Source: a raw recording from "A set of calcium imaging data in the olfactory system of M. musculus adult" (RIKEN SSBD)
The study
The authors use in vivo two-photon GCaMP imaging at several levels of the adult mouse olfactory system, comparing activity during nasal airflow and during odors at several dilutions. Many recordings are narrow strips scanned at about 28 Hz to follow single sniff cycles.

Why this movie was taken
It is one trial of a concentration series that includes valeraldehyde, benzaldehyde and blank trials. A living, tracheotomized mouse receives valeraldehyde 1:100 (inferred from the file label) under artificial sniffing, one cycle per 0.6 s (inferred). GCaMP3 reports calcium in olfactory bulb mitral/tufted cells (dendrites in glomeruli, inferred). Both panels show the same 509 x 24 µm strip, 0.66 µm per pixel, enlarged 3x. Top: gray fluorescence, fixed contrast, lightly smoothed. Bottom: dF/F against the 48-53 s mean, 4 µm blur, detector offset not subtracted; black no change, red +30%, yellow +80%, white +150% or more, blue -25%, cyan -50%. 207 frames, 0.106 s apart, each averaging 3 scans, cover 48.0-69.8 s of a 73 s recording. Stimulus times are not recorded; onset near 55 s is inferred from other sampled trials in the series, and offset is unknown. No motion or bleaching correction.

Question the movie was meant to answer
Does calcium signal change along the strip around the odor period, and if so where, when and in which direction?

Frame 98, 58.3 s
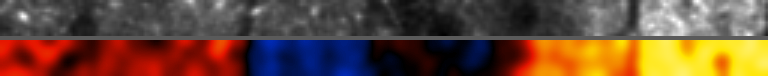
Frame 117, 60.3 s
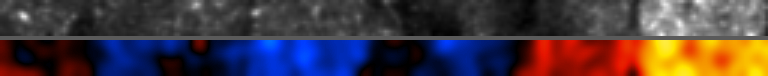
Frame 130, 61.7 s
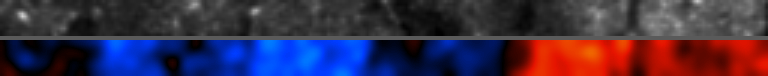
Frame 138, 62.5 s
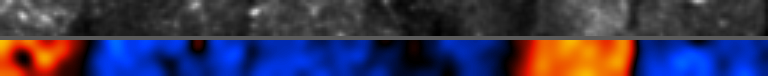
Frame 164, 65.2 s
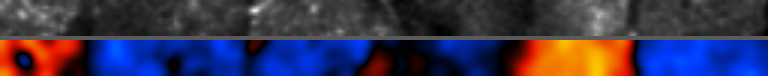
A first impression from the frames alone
Excitation switches glomeruli: the two first responders are re-excited as the last one collapses. Seen: the pre-gap glomerulus is weak at 61.0 s and strong by 61.7-62.3 s. The left-end one is at rest at 61.7 s and bright by 62.5 s. The last glomerulus falls from strong excitation at 61.0 s to below rest by 62.3 s. Opposite changes in neighbouring glomeruli argue against a shared gain or focus change. Inference: sensitive receptor neurons may escape depolarization block or presynaptic inhibition as odor falls, or lateral inhibition from the last glomerulus may lift. A specific response to odor decrease is a third possibility. The pre-gap rise begins about when the last glomerulus still holds its plateau or just before its drop, so the order could separate a common cause from disinhibition.

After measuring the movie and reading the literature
Some glomeruli brighten again when odor ends
When a strong odor pulse probably ended, one spot in the mouse smell center went dark while two others that had faded began pulsing again with each artificial sniff, perhaps because a lingering weak trace of odor still excites the most sensitive inputs; this full swap was seen in one of four odor recordings.

What is missing comes first. The cause could not be tested: there is no odor trace, receptor-axon imaging or blocker, and one trial per condition. The full swap occurs in 1 of 4 odor trials and not in the blank.

Each glomerulus collects one receptor type, so neighbours in this strip are separate odor channels. In valeraldehyde 1:100, L (left end) and PG (before the gap) respond, then fade; the last glomerulus holds a plateau. Around the probable offset, the last falls from 0.49 to 0.15, below its baseline, while PG rises from 0.23 to 0.30 and L from 0.19 to 0.28. Baselines never change by more than 0.010 in L and 0.006 in PG. Lateral motion is about a pixel at most. The swap is real. Its order is not resolved: PG and the last glomerulus depart within the same frame, 61.46 s, and L follows about 0.9 s later. Averaging three scans per frame cannot produce opposite changes, but it limits the timing.

The returning signal pulses with each artificial sniff. L's modulation is 0.010 before odor, 0.008 late in odor and 0.056 afterwards. At 1:900, L keeps its modulation through the odor and stops with it. PG outlasts the odor in 4 of 4 odor trials, and fades sooner at the weaker dose for both odors. I infer (about 55%) that a weak residue again drives sensitive inputs that the full dose had adapted, blocked or inhibited.

Several measurements go against this. L's high-dose failure appears with only one of two odors. PG rises above its end-of-odor level only in the main trial. L falls in two of the three other odor trials. Release from the last glomerulus alone is unlikely, since in benzaldehyde 1:100 it is silent well before L rises; yet G3 falls there at the right time, so wider disinhibition remains possible (about 15%). A true OFF response is also possible (about 20%).

A second feature is the sniff phase. Relative to another region of the same strip, PG's post-odor pulsing moved 222-251 ms, nearly half a cycle, in three of three odor trials with a usable reference, and at most 15 ms in the blank. In the main trial this is inconclusive: PG and G3 moved together, so a clock slip is not excluded. Late responses to weak odor, or odor carried back on outflow, could explain it; neither was tested.

The nearest opened paper, PMC13066794, reports inverted post-odor patterns in mouse mitral/tufted glomeruli, leaving dose untested and sniff phase unreported in what I read. PMC6397952 reports decrement responses; PMC11908152 reports weakening of sensitive glomeruli at high dose. The swap is a new case of a known kind. The source paper was not available.

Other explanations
1. Lateral disinhibition: about 15%. Needs a blocker or finer timing (neither possible here). For: PG rise and last glomerulus fall coincide within a frame. Against release from the last glomerulus specifically: in benzaldehyde 1:100 it is already below baseline by 59.5-61 s, while L rises only after offset; in benzaldehyde 1:300 the last and G3 fall and L falls too; in the main trial G2 is not released. Not excluded: release from other glomeruli; in benzaldehyde 1:100 G3 does fall at the offset, just before L rises.
2. True OFF or decrement response: about 20%. For: published cases. Against: L gives none in 2 of 4 odor trials; the activity lasts over 7 s, sniff by sniff.
3. Odor returning on outflow, or a change in sniff or valve phase: about 7% as a separate cause. It would account for the phase shift; a clock slip cannot be excluded in the main trial.
4. Motion, focus, gain, bleaching: under 3% (opposite signs).
5. Second odor pulse or line contamination as such: about 3%. The blank shows only a small L increase that stops near 61.5 s.

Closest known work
Nearest, opened: PMC13066794 (parts read). Same: mouse mitral/tufted dendrites in glomeruli, 5 s odor, anticorrelated ON and OFF patterns, with rebound and suppression after offset; release of inhibition suggested. Differs: awake, no sniff-cycle phase, concentration scaling stated as untested. Left as new: a dose comparison in single trials, re-excitation of glomeruli that were ON responders, and the sniff phase of the later activity.
Also opened in parts: PMC6397952, mitral/tufted cells responding to concentration decrements, spikes. PMC11908152, sensitive mitral/tufted glomeruli respond less at high dose, explained by inhibition. PMC4585128, glomerular habituation is peripheral; cites Lecoq 2009 for high concentration. PMC3578271, OFF responses in juxtaglomerular cells. PMC9925048, offset motifs in locust receptor neurons. PMC3626767, retronasal input maps; notes that exhalation phase might mark them.
Not openable: Lecoq 2009, PMC6666444; PMC8474653; PMC2269541. Patterson 2013 (odor afterimage) is cited in PMC13066794 but was not opened.

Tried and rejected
Lateral motion. Shared gain or focus change (opposite signs). PG leading the last glomerulus: not resolved. My first draft's claim that PG follows the last glomerulus, and that the rise repeats in 2 of 3 other odor trials: withdrawn. Disinhibition by the last glomerulus alone. Raw phase shifts depend on the assumed sniff period by about 25 ms per 0.001 s, so clock-free differences replaced them. Averaging: each frame is the mean of 3 scans, 5.7 samples per sniff, which cannot create a swap of opposite signs but limits ordering to about 0.1 s. The dF/F display ignores detector offset, so percentages are unsafe; directions were checked in the gray panel. The excerpt ends at 69.8 s, so full recovery is unseen.

